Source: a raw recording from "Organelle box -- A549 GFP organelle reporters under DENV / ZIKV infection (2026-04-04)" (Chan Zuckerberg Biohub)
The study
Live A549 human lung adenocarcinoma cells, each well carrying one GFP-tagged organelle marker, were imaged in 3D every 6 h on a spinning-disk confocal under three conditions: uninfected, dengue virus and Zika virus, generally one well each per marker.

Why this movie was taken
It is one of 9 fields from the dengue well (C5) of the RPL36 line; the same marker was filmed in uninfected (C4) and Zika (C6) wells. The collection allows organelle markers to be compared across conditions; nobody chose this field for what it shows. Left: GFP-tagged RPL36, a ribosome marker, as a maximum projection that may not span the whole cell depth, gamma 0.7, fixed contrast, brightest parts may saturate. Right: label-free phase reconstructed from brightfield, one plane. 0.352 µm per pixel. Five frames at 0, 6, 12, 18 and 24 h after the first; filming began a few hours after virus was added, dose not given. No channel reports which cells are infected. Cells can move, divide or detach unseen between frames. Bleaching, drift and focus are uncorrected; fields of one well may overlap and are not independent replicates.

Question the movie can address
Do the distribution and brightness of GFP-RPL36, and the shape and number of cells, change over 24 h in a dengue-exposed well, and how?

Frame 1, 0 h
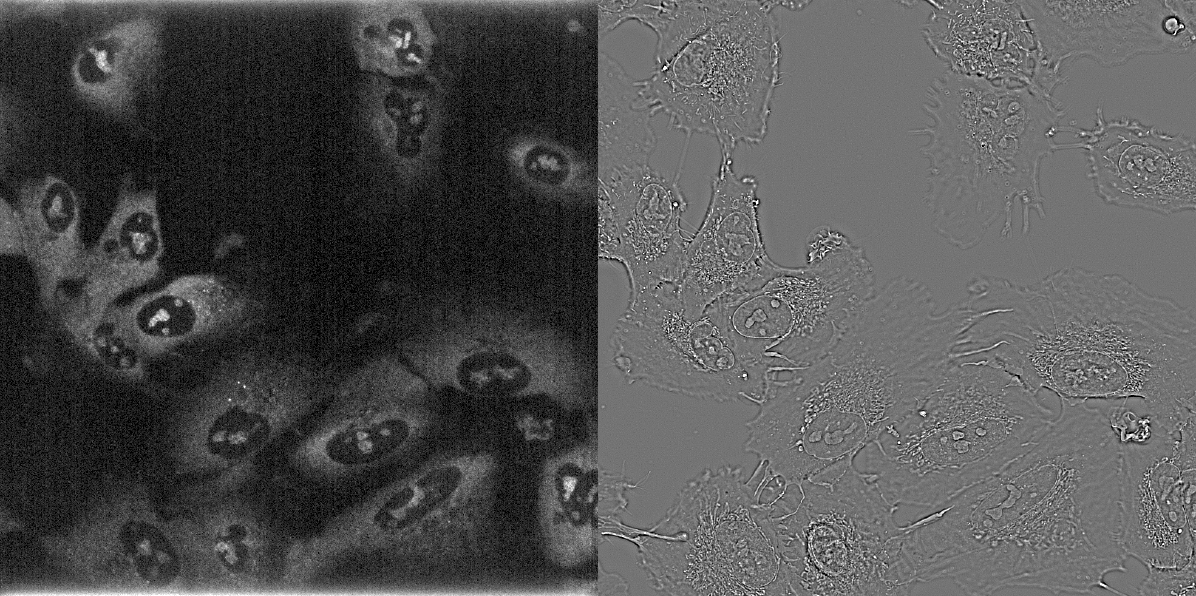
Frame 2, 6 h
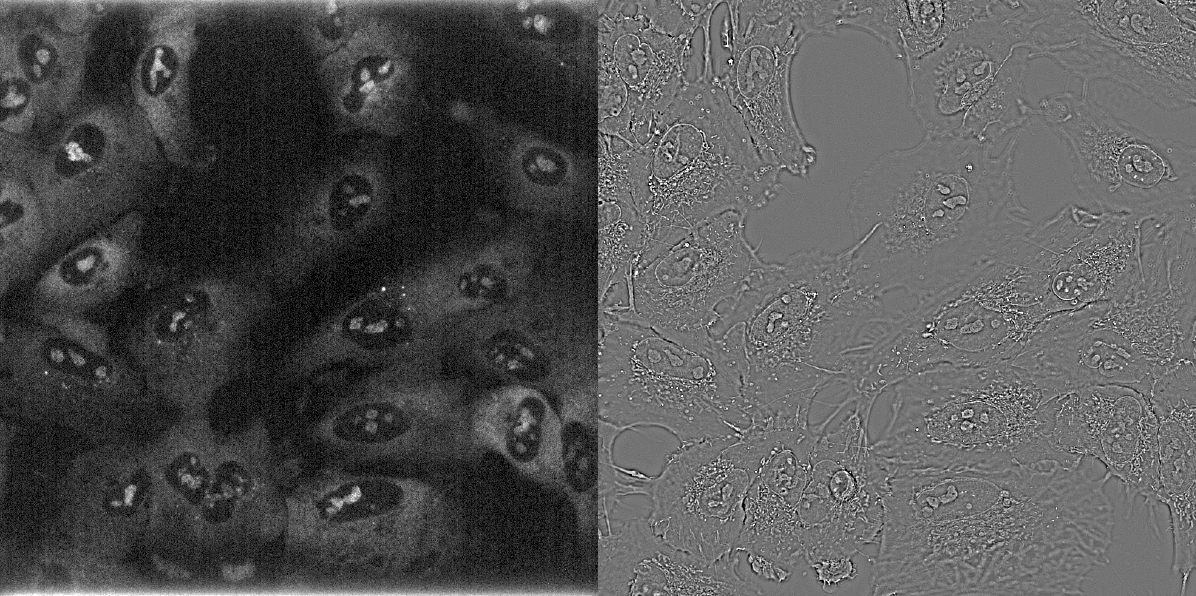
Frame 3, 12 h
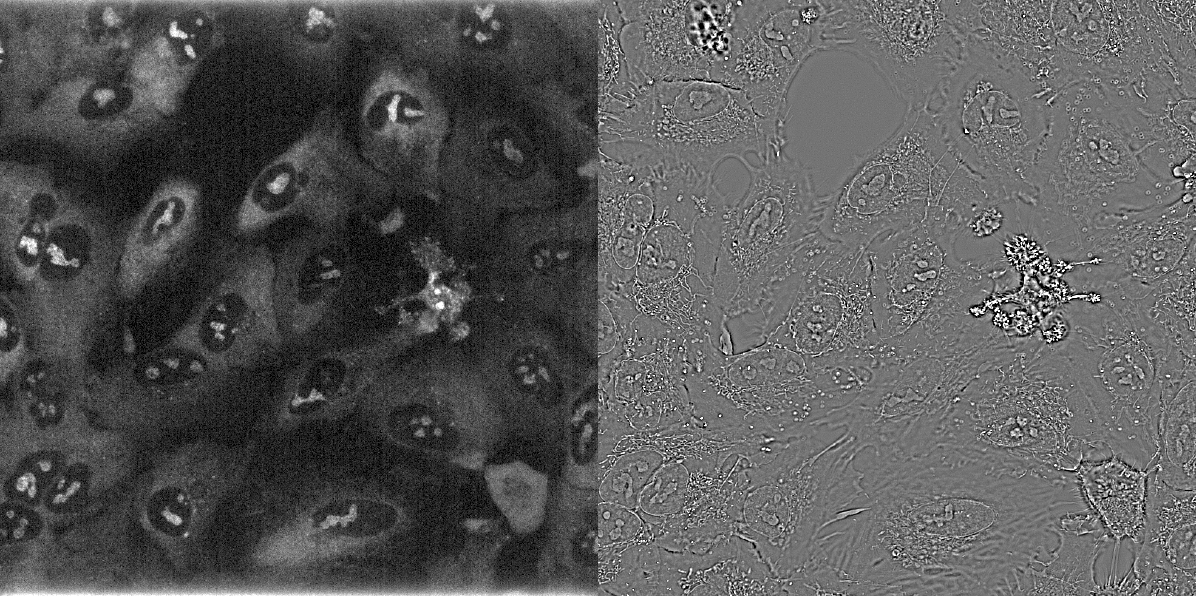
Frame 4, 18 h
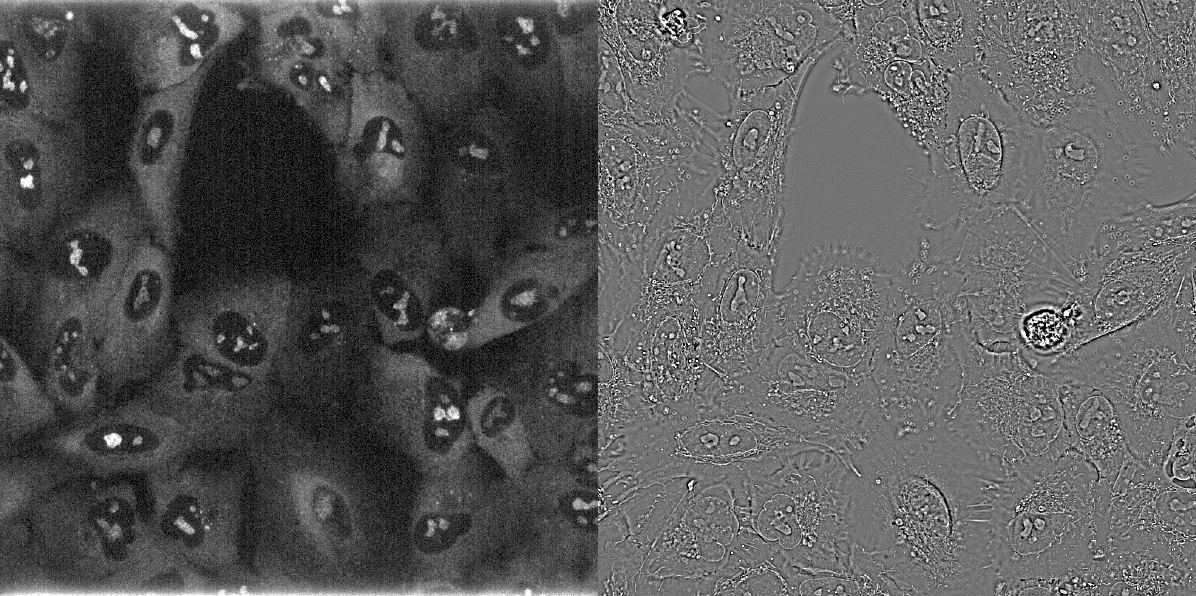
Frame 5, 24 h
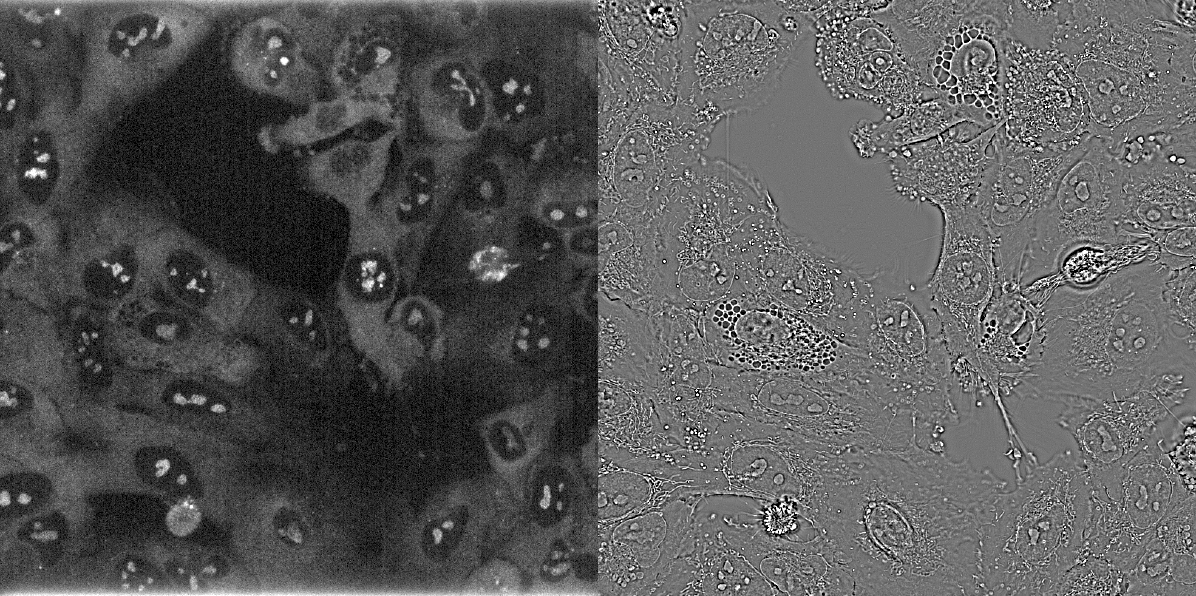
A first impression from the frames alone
Abrupt perinuclear vacuolation in a few cells, with RPL36 excluded from the vacuoles. At 24 h, large clear vacuoles crowd around the nucleus in three cells, and no cell is clearly vacuolated at 18 h. RPL36 is missing from many vacuoles in two of the cells, so the lumens lack ribosomes, but their nucleoli persist. Neighbours in the same layer look unaffected, which suggests a cell-by-cell switch rather than a well-wide medium effect. Swollen ER, endolysosomes or macropinosomes are all possible. Per the notes, two uninfected fields at the same time lack the phenotype, while another dengue field and a Zika field show it. A link to infection is therefore plausible but unproven.

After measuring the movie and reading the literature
Ribosome-poor vacuoles fill some virus-exposed cells
By the last frame, clear bubbles low in a ribosome protein had filled at least one human lung cell in each of four fields from dengue- or Zika-exposed wells and none in two unexposed fields, but which cells were infected is unknown.

Whether these cells are infected, and which organelle swells, was not tested and cannot be with this marker. What is seen is narrower. At 24 h three flat cells in this dengue-exposed field are packed with clear vacuoles around the nucleus, at places that show none at 18 h. They hold 27, 40 and 10 detected vacuoles, with median diameters of 2.6-3.3 µm; clustered detections in this field go 0, 0, 1, 0, 64.

RPL36 is depleted in the lumens. With channels aligned on nucleoli, median lumen-to-rim GFP is 0.68, 0.80 and 0.87 in the three cells, but 7, 30 and 40% of lumens are not below 0.9. Unaligned ratios are weaker. The vacuoles lie in a single phase plane, so the GFP projection did not make them; it would hide exclusion rather than create it. Depletion says 'not cytosol'; it does not separate ER, endosome and macropinosome.

By unblinded eye, vacuolated cells occur at 24 h in 4 of 4 exposed fields (three dengue, one Zika) and 0 of 2 uninfected fields. Each condition is one well, so this cannot separate virus from well; treated as independent fields it would still be a 1-in-15 split. The detector gave zero clusters in 10 of 10 uninfected frames, but is unreliable in other exposed fields: it peaks at 31 in DENV_1 at 12 h through debris and almost misses that field's vacuolated cell at 24 h.

The word 'switch' is not supported. Cavities are already visible in one DENV_1 cell at 18 h, and some ZIKV_6 cells look swollen then. Six-hour gaps would make slow growth look sudden.

I favour late flavivirus-associated vacuolation (about 0.7), probably of the ER (about 0.55). Main rivals are endolysosomes or macropinosomes, a well effect, and a response to dead neighbours, which look more numerous in exposed fields. The nearest paper I opened is a review of ER-derived vacuoles and paraptosis-like death in Zika infection (PMC6971992); dengue vacuoles are reported in blood monocytes (PMC8121593). What remains new is dengue-exposed A549 cells with ribosome-poor lumens. The primary Zika paper was not readable, and a live-ER dengue study has no mention of vacuoles. Next test: which marker rims the vacuoles in the archive's NCLN (ER) and LAMP1 lines, with blind counts over all 27 RPL36 fields.

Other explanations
Compartment: 1. Endolysosomes or macropinosomes, about 0.35. For: clear lumens of several µm; drug-induced macropinosome vacuoles are reported in A549 (PMC9267113, abstract only). Against: nothing decisive; RPL36 absence fits any membrane-bound lumen. The remaining 0.1 is other or mixed compartments.
Cause: 2. Well effect rather than virus (inoculum, evaporation, secreted cytokines), about 0.2. For: one well per condition, so well and virus are confounded; dengue vacuolation of blood monocytes is tied to TNF-alpha (PMC8121593). Against: two exposed wells show it and many neighbours do not, though cells may differ in sensitivity.
3. Response to, or uptake of, dead neighbours, about 0.1. For: the exposed fields contain many more dead or rounded bodies by eye than the uninfected ones (not counted). Against: lumens are clear and GFP-poor.
4. Lipid droplets, below 0.05: usually bright in phase, whereas these lumens are darker than their rims.
5. Imaging artefact, below 0.02. The vacuoles are seen in a single phase plane, so projection cannot create them; phase reconstruction can sharpen rims, but GFP independently shows holes. Projection fills holes in, so it weakens exclusion. Gamma was undone before measuring. Sparse 6 h sampling could make a gradual change look abrupt.

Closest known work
Nearest opened: PMC6971992 (passages read), a review: Zika causes extensive ER-derived vacuoles and paraptosis-like death. Same: flavivirus, massive clear vacuoles. Left as new: dengue-exposed A549 epithelial cells, and the RPL36 measurement of the lumens.
PMC7508361 (passages read): Zika in human myoblasts, vacuoles by TEM at 48 h; other cell, other virus.
PMC9555206 (passages read): Zika vacuoles in neural progenitors; its text places the original finding in HeLa, fibroblasts and astrocytes.
PMC8121593 (passages read): dengue with whole blood, vacuolated monocytes 82.5% against 24.1% in mock at 24 h; same virus, other cell, TNF-alpha linked.
PMC9640912 (opened, no match for vacuole, swelling, dilatation or A549): live ER reporter in dengue infection.
PMC11721386 (opened, no match for vacuoles or paraptosis): review of ER in flavivirus infection.
PMC5470047 (Monel 2017; not readable): primary Zika study; whether it tested dengue or A549 is unverified.
PMC9267113 (abstract only): drug-induced methuosis in A549.

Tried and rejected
A first detector missed visible cell B; its negatives were discarded. The second one passed the main-movie positive control but marks dead bodies and nearly misses the large DENV_1 vacuoles, so counts in DENV_7, DENV_1 and ZIKV_6 are not used for timing. Unregistered GFP ratios were weaker (A 0.90) and were replaced by ratios using an independent nucleolar registration. In uninfected_6 two early cells show small bright beads (6 and 12 h); I did not count them because they are bright granules without clear lumens, an unblinded judgement. DENV_4, ZIKV_0, ZIKV_4 and uninfected_8 were not opened (five-movie limit). My first version said vacuoles were confined to 24 h and fields were similarly confluent; the first is narrowed to the main movie and the second, unmeasured, is dropped.

